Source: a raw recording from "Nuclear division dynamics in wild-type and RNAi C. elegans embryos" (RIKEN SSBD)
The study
A collection of 3D time-lapse recordings of early C. elegans embryos, either wild type (N2) or with one gene silenced by RNAi, made to measure nuclear division dynamics.

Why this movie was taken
It is one recording of many, and was not chosen for what it shows, so it may be uneventful. The gene silenced here is C35D10.13; the record does not say what it does or how the RNAi was delivered. The imaging is label-free DIC, so there is no fluorescent marker and grey levels show optical relief. The six panels are six focal planes of the same embryo, 3.5 µm apart, in reading order; a nucleus can pass from one panel to the next, and anything outside or between these planes may be missed. Scale 0.158 µm per pixel. There are 180 frames, 40 s apart, from 0 to 119.3 min; time since fertilisation is not recorded. Anterior is not marked. Each frame was shrunk and divided by its median brightness, so overall brightness changes cannot be interpreted. Twenty frames are missing from this copy and are black; these are gaps, not events.

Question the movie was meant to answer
When and where do nuclei divide in this early embryo after RNAi of C35D10.13?

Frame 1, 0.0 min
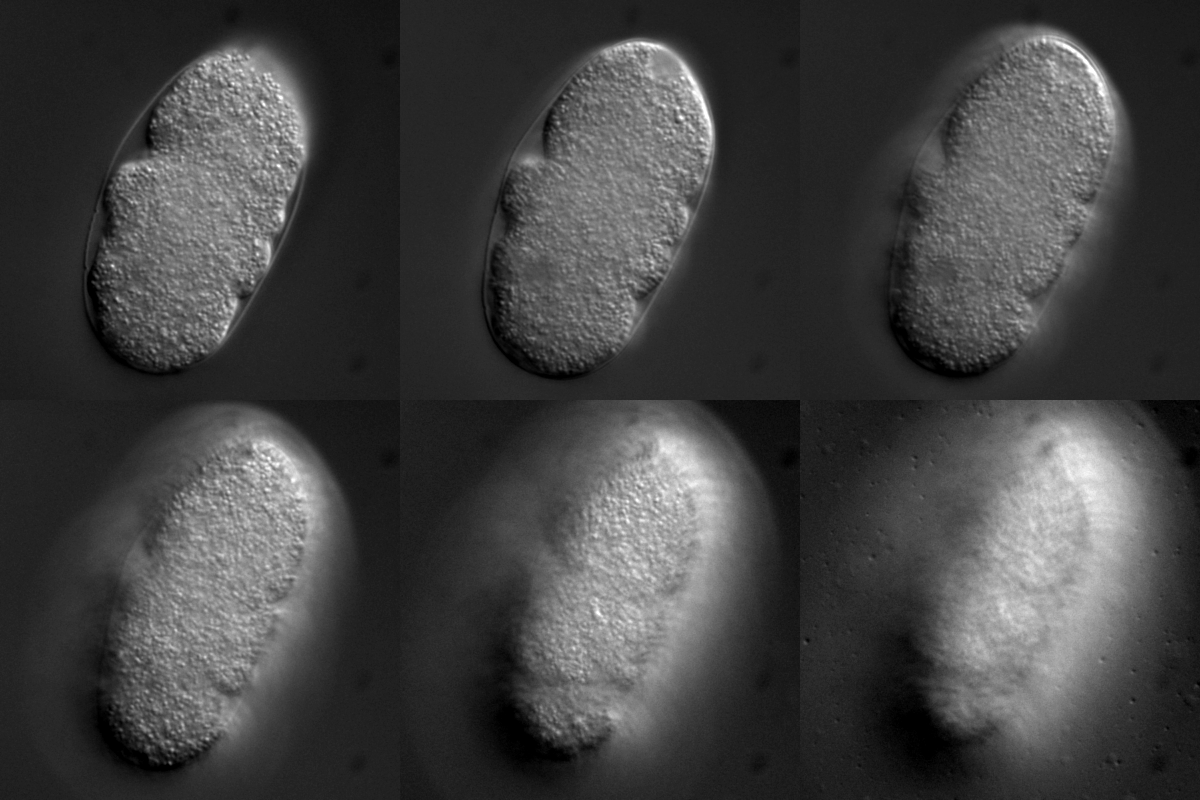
This is a one-cell C. elegans embryo inside its eggshell, a zygote packed with yolk granules and other organelles that give the cytoplasm its rough DIC relief. Nuclei exclude these granules, so they should appear as smooth discs, and a spindle as a smoother zone among them. In wild type, after meiosis ends, sperm-derived centrosomes trigger polarity: the actomyosin cortex contracts away from the future posterior, PAR proteins sort into two domains, and the pronuclei grow, meet and enter the first mitosis. The off-centre spindle then divides the zygote into a larger AB and a smaller P1, which go on to divide asynchronously. The recording asks whether this timetable and geometry hold after RNAi of C35D10.13.

The zygote is now probably in this contractile phase. Its cortex is drawn into a deep notch on one flank and several shallower folds on the opposite side, pulling the surface away from the shell, while the cytoplasm remains continuous between them. That fits ruffling and perhaps early pseudocleavage, a transient constriction, better than cytokinesis, because no spindle or pair of daughter nuclei is visible. No pronucleus is distinct; a faint smoother patch toward one pole and a small clear area at the other are only candidates. Which pole is anterior remains open.

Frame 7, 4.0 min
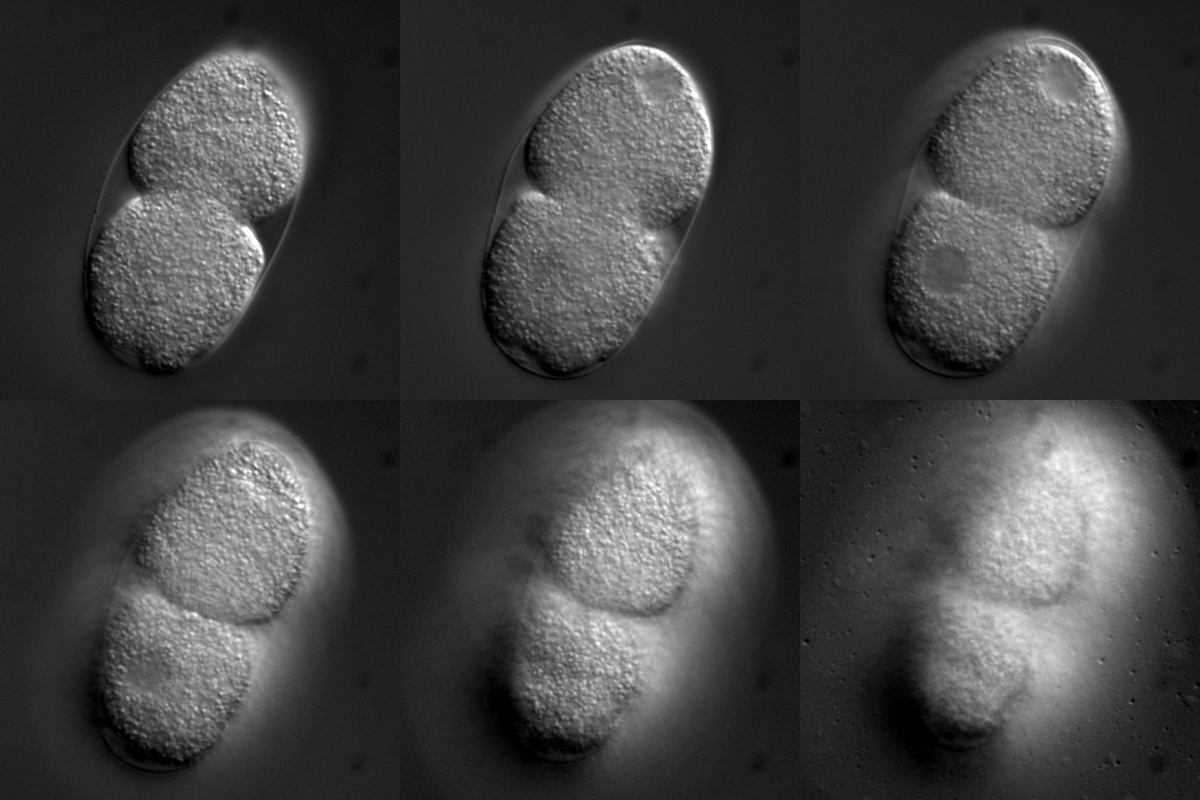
The zygote's cortex is gathering its contractility into one deep constriction, probably the pseudocleavage furrow, while two pronuclei grow into view. The early note's faint candidates now hold up: a smooth disc has sharpened in one half by about 1.3 min, and a second has enlarged close against the opposite pole.

Folds came and went mainly in the half with the first disc, while the other half stayed smoother. This gradient suggests that the smooth half is posterior, with the sperm pronucleus at its pole, and the ruffled half anterior, with the oocyte pronucleus. Actomyosin flow toward the anterior would produce such a pattern.

From about 2.7 min the furrow deepened quickly and the ruffles faded. A boundary crosses several focal planes, but granular cytoplasm still bridges the lobes in others, so separation is incomplete. Cytokinesis remains possible, but no preceding spindle was seen, and a nucleus pressed against a pole fits a pronucleus better. Relaxation of the furrow and pronuclear migration would settle it.

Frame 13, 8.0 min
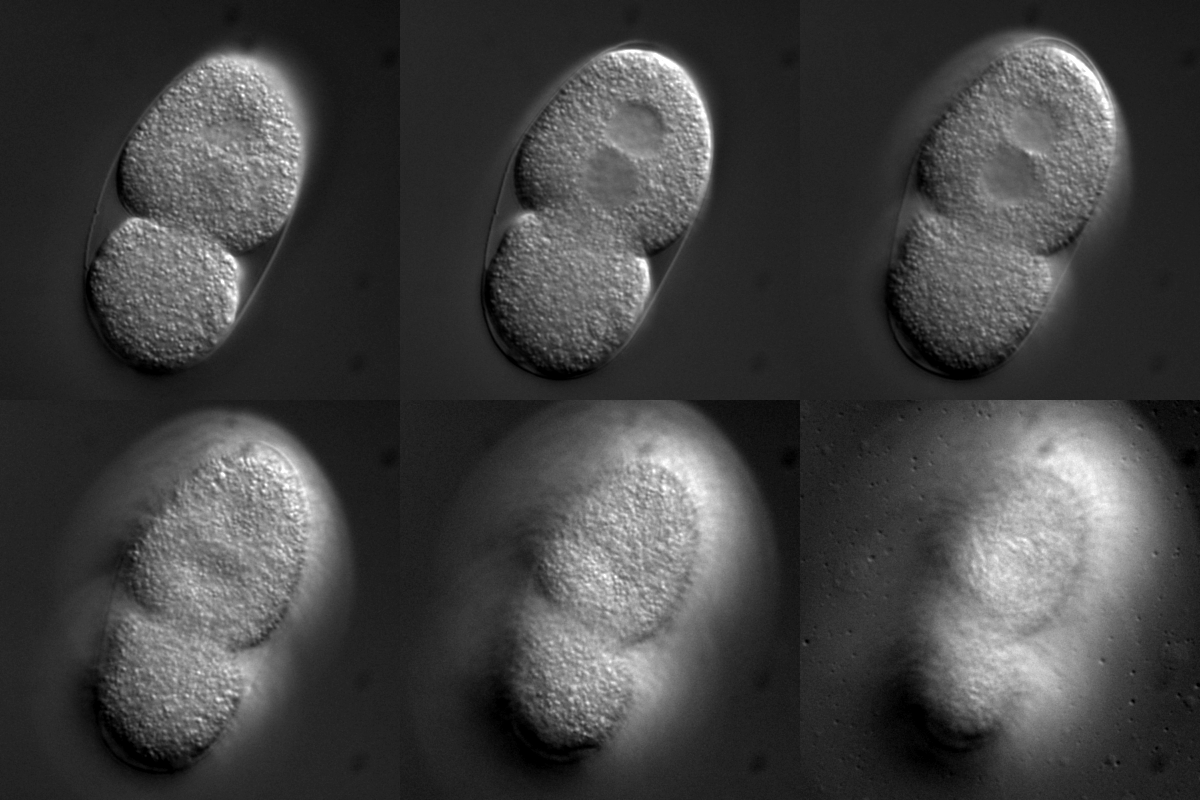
The two pronuclei are coming together, which settles the earlier question: the constriction is a pseudocleavage furrow in an undivided zygote. The presumed oocyte pronucleus left the ruffled half and passed through the furrow, which only connected cytoplasm would allow. It also supports that half as anterior and the pole with the other pronucleus as posterior.

The oocyte pronucleus moved little until about 5.3 min, reached the furrow by 6.7 min, looked flattened within it at 7.3 min, and by 8.0 min lay beside its partner. In wild type, dynein hauls this pronucleus along microtubules from the sperm centrosomes; as it nears them it speeds up, and the same machinery probably acts here. The sperm pronucleus meanwhile enlarged and moved off its pole.

The furrow remains deep but has shifted anteriorly, and its boundary is fainter in the middle planes, perhaps the start of relaxation. Pronuclear growth and migration therefore work after this RNAi. Both nuclei remain smooth discs, with no spindle yet.

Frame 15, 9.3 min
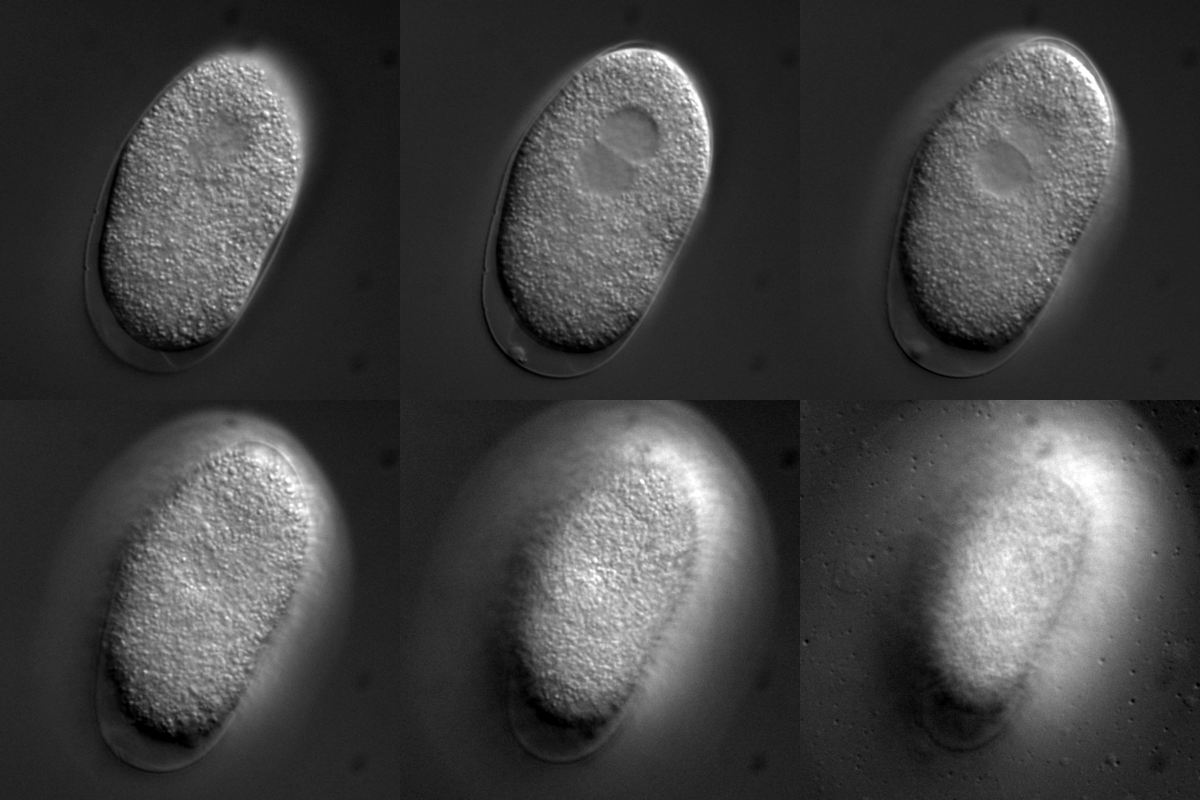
The zygote has relaxed its pseudocleavage furrow and its pronuclei have met. The constriction was already shallow at 8.7 min, and by 9.3 min the cell is a smooth ovoid in every plane, confirming that the furrow was never cytokinesis. In wild type, anterior-directed cortical flow wanes around pronuclear meeting; a similar loss of actomyosin tension probably lets the cell round out here. As it does, the anterior cortex draws back from the shell, and a small body appears in that gap. This is probably a polar body, which would support calling that end anterior.

The pronuclei now press together along a flattened border in the posterior half, but remain separate, with clear outlines. The pair is also tilted, the sperm pronucleus favouring shallower panels and the oocyte pronucleus deeper ones. They have scarcely moved toward the cell centre, so centration and rotation of the pronuclear-centrosome complex, the usual next step, are not yet evident.

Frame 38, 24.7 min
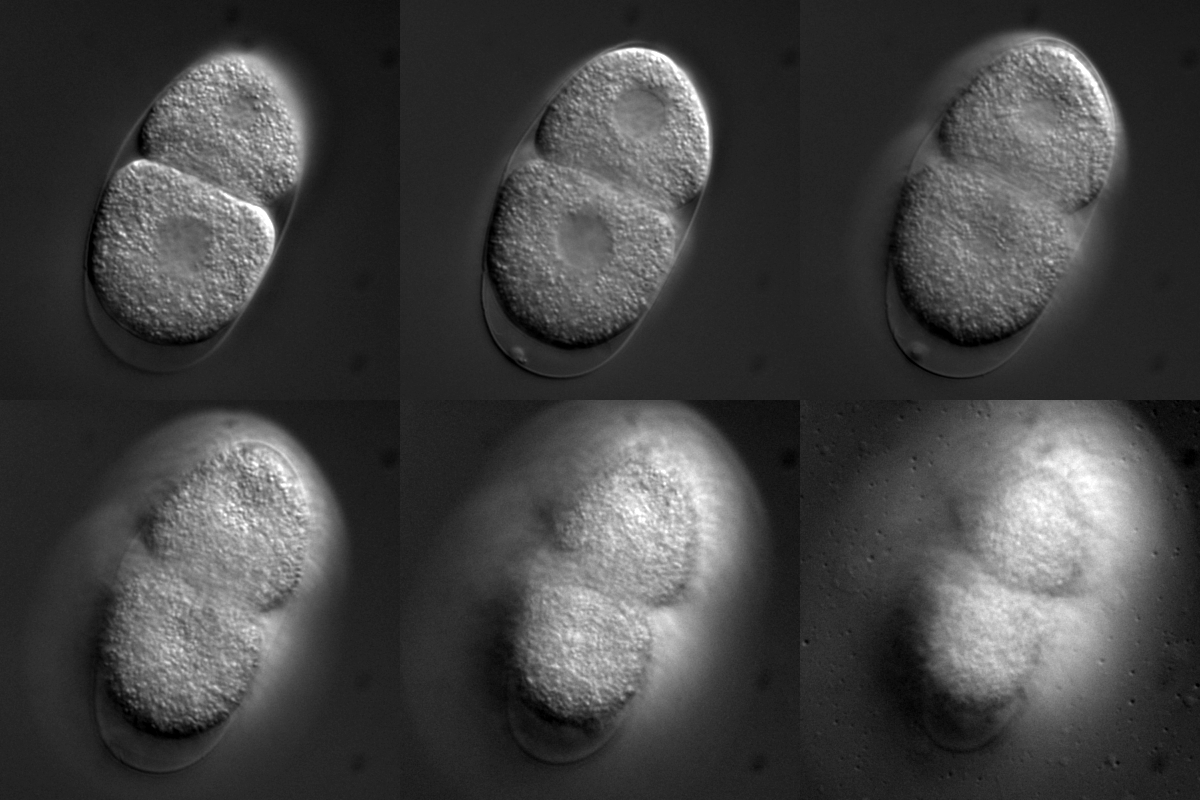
The zygote has completed its first mitosis and is now two cells, each with a growing interphase nucleus. The pronuclear pair had reached the cell centre by 12.0 min, so the centration missing earlier does occur; rotation is not resolved. By 14.7 min the clear nuclear discs had shrunk to a faint smooth patch, consistent with envelope breakdown, and by 15.3 min a spindle lay along the long axis. Its two smooth, granule-free poles moved apart by 16.0–16.7 min, the mark of anaphase, and the first furrow notches formed at 16.7 min. A boundary crossed the embryo by 19.3 min.

The larger daughter lies at the presumed polar-body end, so it is probably AB and the smaller is P1, supporting the assigned axis. The posterior spindle pole had come closer to its cortex than the anterior one, which accounts for the unequal cut; stronger cortical pulling, as in wild type, probably displaced it, though no force is measured here.

Nuclei re-formed by 22.0 min and have since enlarged, probably through nuclear import, while a deeper cleft shows the cells rounding at their edges. First division therefore proceeds, with the expected geometry, after this RNAi.

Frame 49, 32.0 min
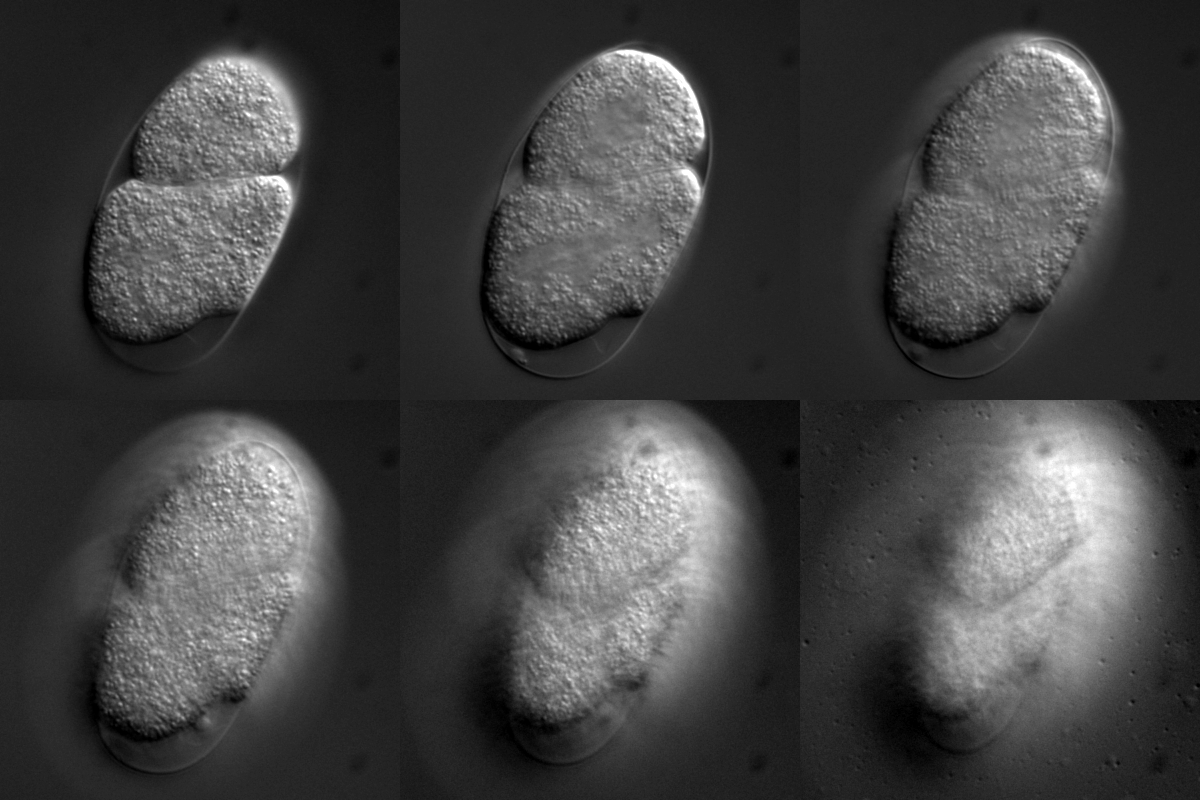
AB has entered mitosis ahead of P1 and is now beginning to cleave. Its nucleus kept growing until about 28.0 min, lost contrast by 29.3 min, and by 30.7 min had given way to a narrow smooth band, consistent with envelope breakdown and a spindle lying across the embryo's long axis. By 32.0 min the band is long and oblique, AB has widened, and a furrow indents its free anterior surface, so it is probably in anaphase or telophase, though chromosomes are not resolved.

P1 kept a clear nucleus at 30.7 min and shows only a faint patch at 32.0 min, probably its own envelope breakdown. A lag of roughly two minutes resembles wild type, where P1's smaller share of PLK-1 and CDC-25 and its stronger replication checkpoint delay it.

The AB–P1 border has tilted as one side of AB pushed posteriorly. In wild type, the shell skews the elongating spindle this way, making that daughter ABp and setting the dorsal side. Asynchrony and AB spindle orientation therefore look normal so far.

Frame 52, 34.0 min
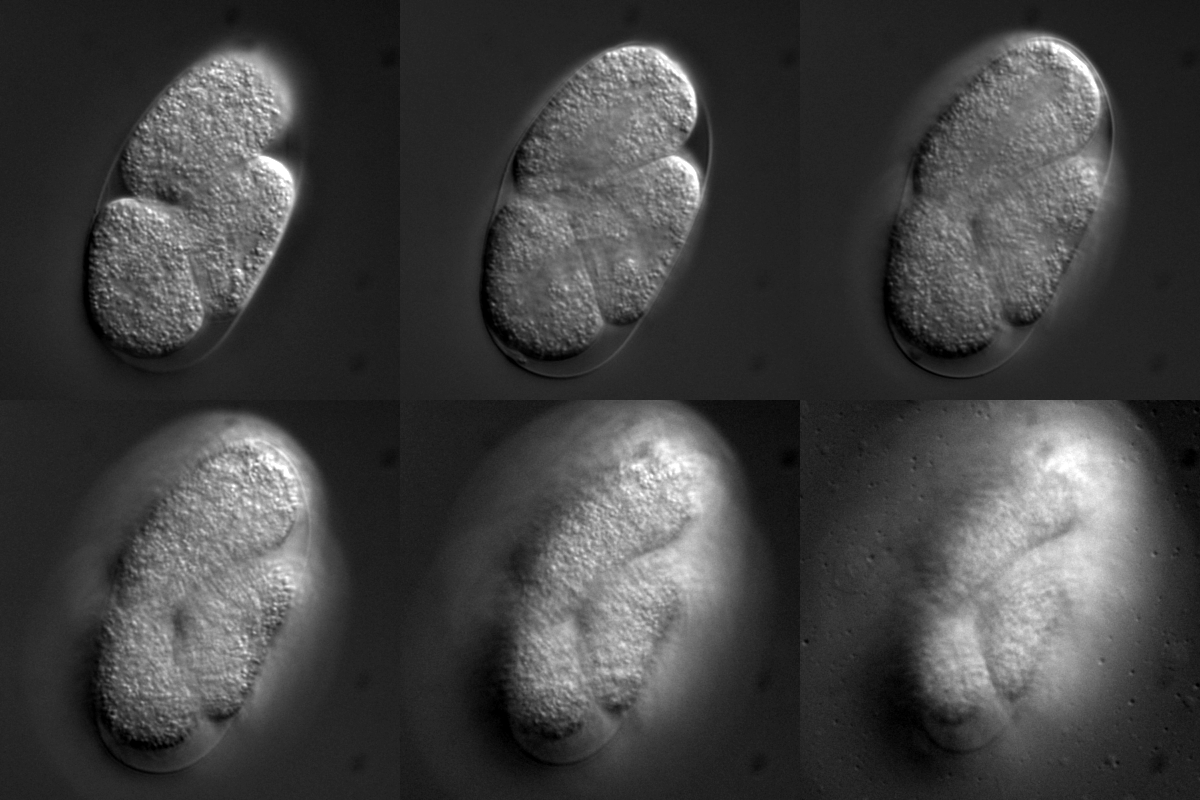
AB is completing cytokinesis, making three cells. Its furrow deepened quickly by 32.7 min and set off a distinct daughter lobe in the deeper planes. A boundary was clear from the middle planes downward by 33.3 min and in a shallower plane by 34.0 min. The contractile ring therefore probably closes unevenly, from the anterior surface and deep side, although the tilted boundary could also shift between planes. Complete closure is not established.

As they separate, one daughter keeps the anterior pole, while the other slides posteriorly along the shell and wedges against P1, whose lower end is displaced to the opposite flank. This strengthens the earlier reading: the sliding cell is probably ABp, on the future dorsal side. A smooth patch in ABa may be a spindle pole or re-forming nucleus.

P1 has not furrowed but has lengthened, with a diffuse smooth zone along its long axis. This suggests a spindle, probably rotated to that axis by dynein pulling at the cortex, although the rotation itself was not resolved.

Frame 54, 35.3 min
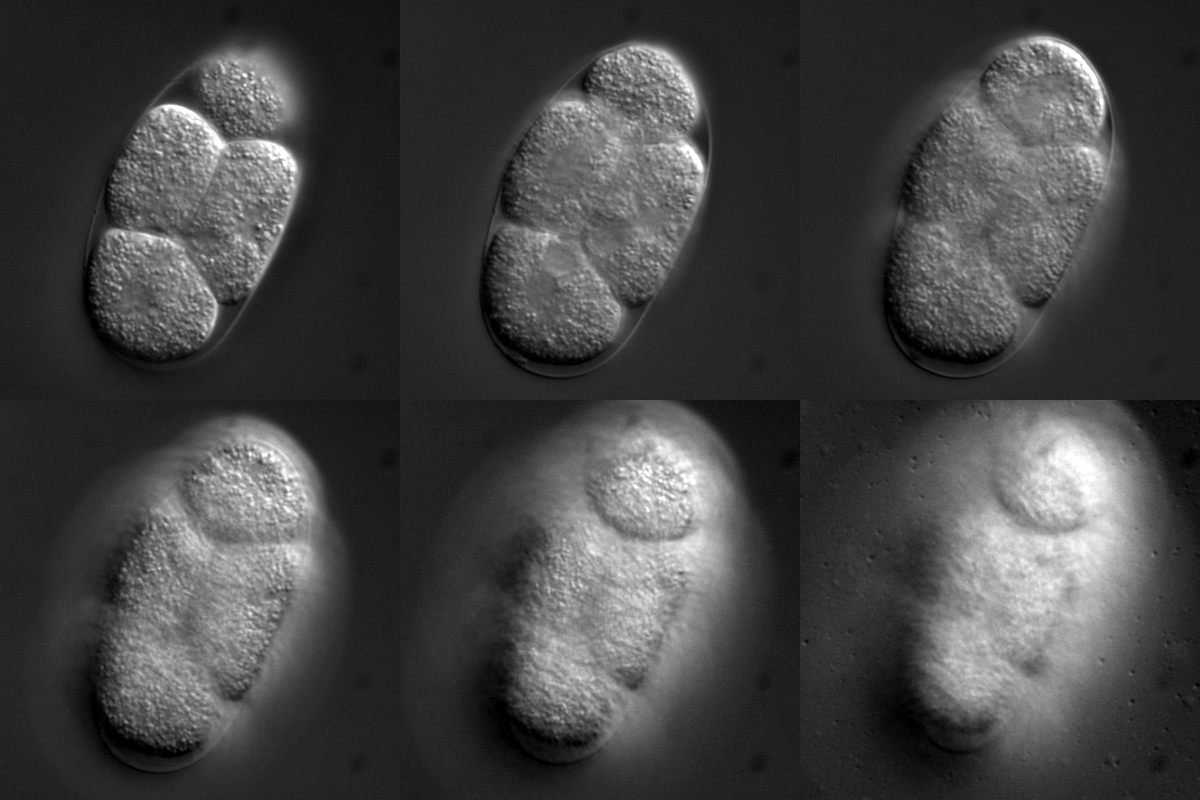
P1 has cleaved within about 80 s of showing no furrow, which brings the embryo to four cells. The elongated posterior cell is now split by a boundary visible in most planes, running across its former long axis. This supports the earlier inference that its spindle lay lengthwise. The middle daughter is probably EMS and the polar one P2. P2 looks smaller, as expected from an off-centre spindle, but it also lies deeper, so the panels cannot give a true volume ratio. P1 still trails AB by roughly two minutes.

The cells form the usual diamond: ABa anterior, ABp and EMS on opposite flanks, P2 posterior. P2 touches ABp in the middle planes; in wild type, APX-1 on P2 signals through GLP-1 at this contact to distinguish ABp from ABa.

ABa is rounder, and the smooth patch within it is larger and clearer, probably a re-forming nucleus. Patches in EMS and P2 could be nuclei or spindle remnants. Both second-round divisions therefore proceed after this RNAi.

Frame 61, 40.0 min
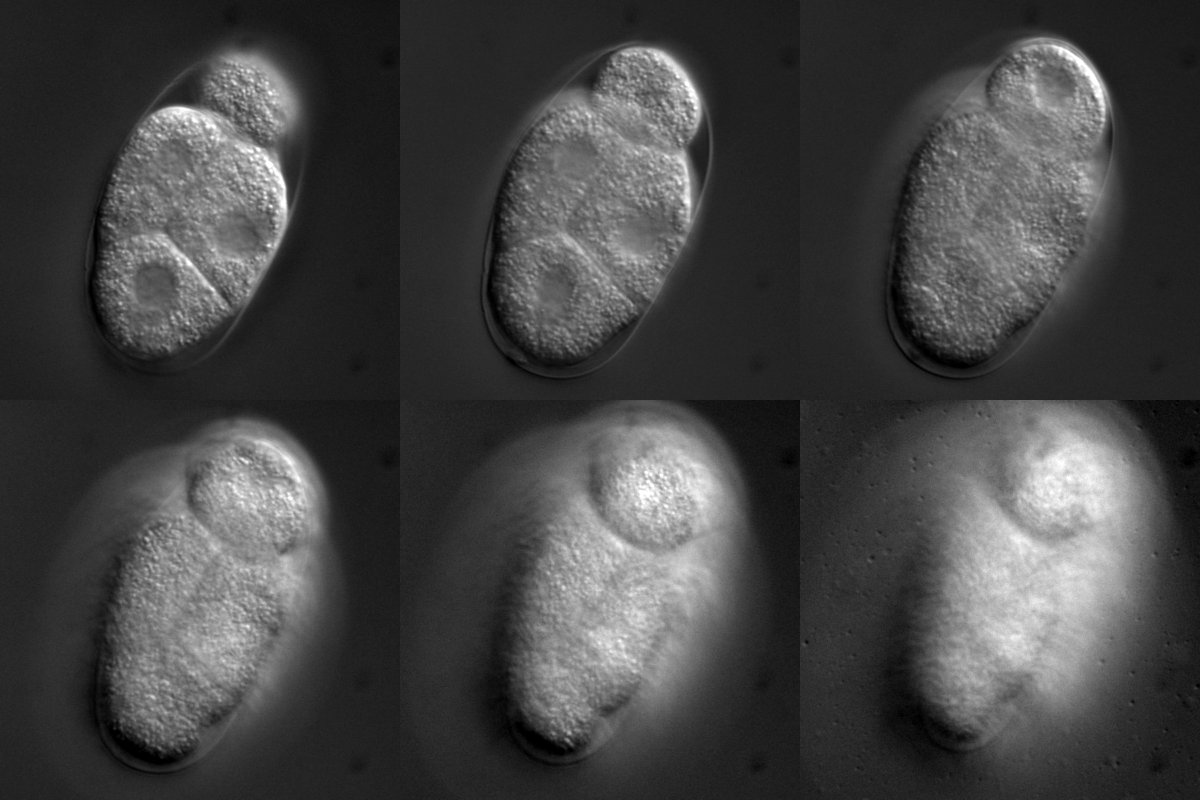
The embryo is in four-cell interphase: all four cells have rebuilt nuclei, and none shows a spindle or furrow. This confirms that the earlier patches were, or soon became, nuclei. ABa's grows most visibly, moving off the border with its neighbours into the cell centre by about 38.7 min, probably centred by microtubules while import swells it. The nucleus of ABp, the flank cell that slid posteriorly, is distinct by 39.3 min and that of EMS by 40.0 min; P2's is clear by 38.7 min in a deeper plane. Drift through focus affects these times, so they do not give a reliable order.

The cells meanwhile relax from mitotic rounding and press together. The clefts between ABa, ABp and EMS fill in from about 37 min, and ABa's borders with ABp and EMS straighten, probably through falling cortical tension and adhesion, such as HMR-1 cadherin. P2 stays rounder behind a deep cleft, but still meets both neighbours in the middle planes. In wild type, P2 also signals there to EMS through Wnt and MES-1/SRC-1; these images cannot test that.

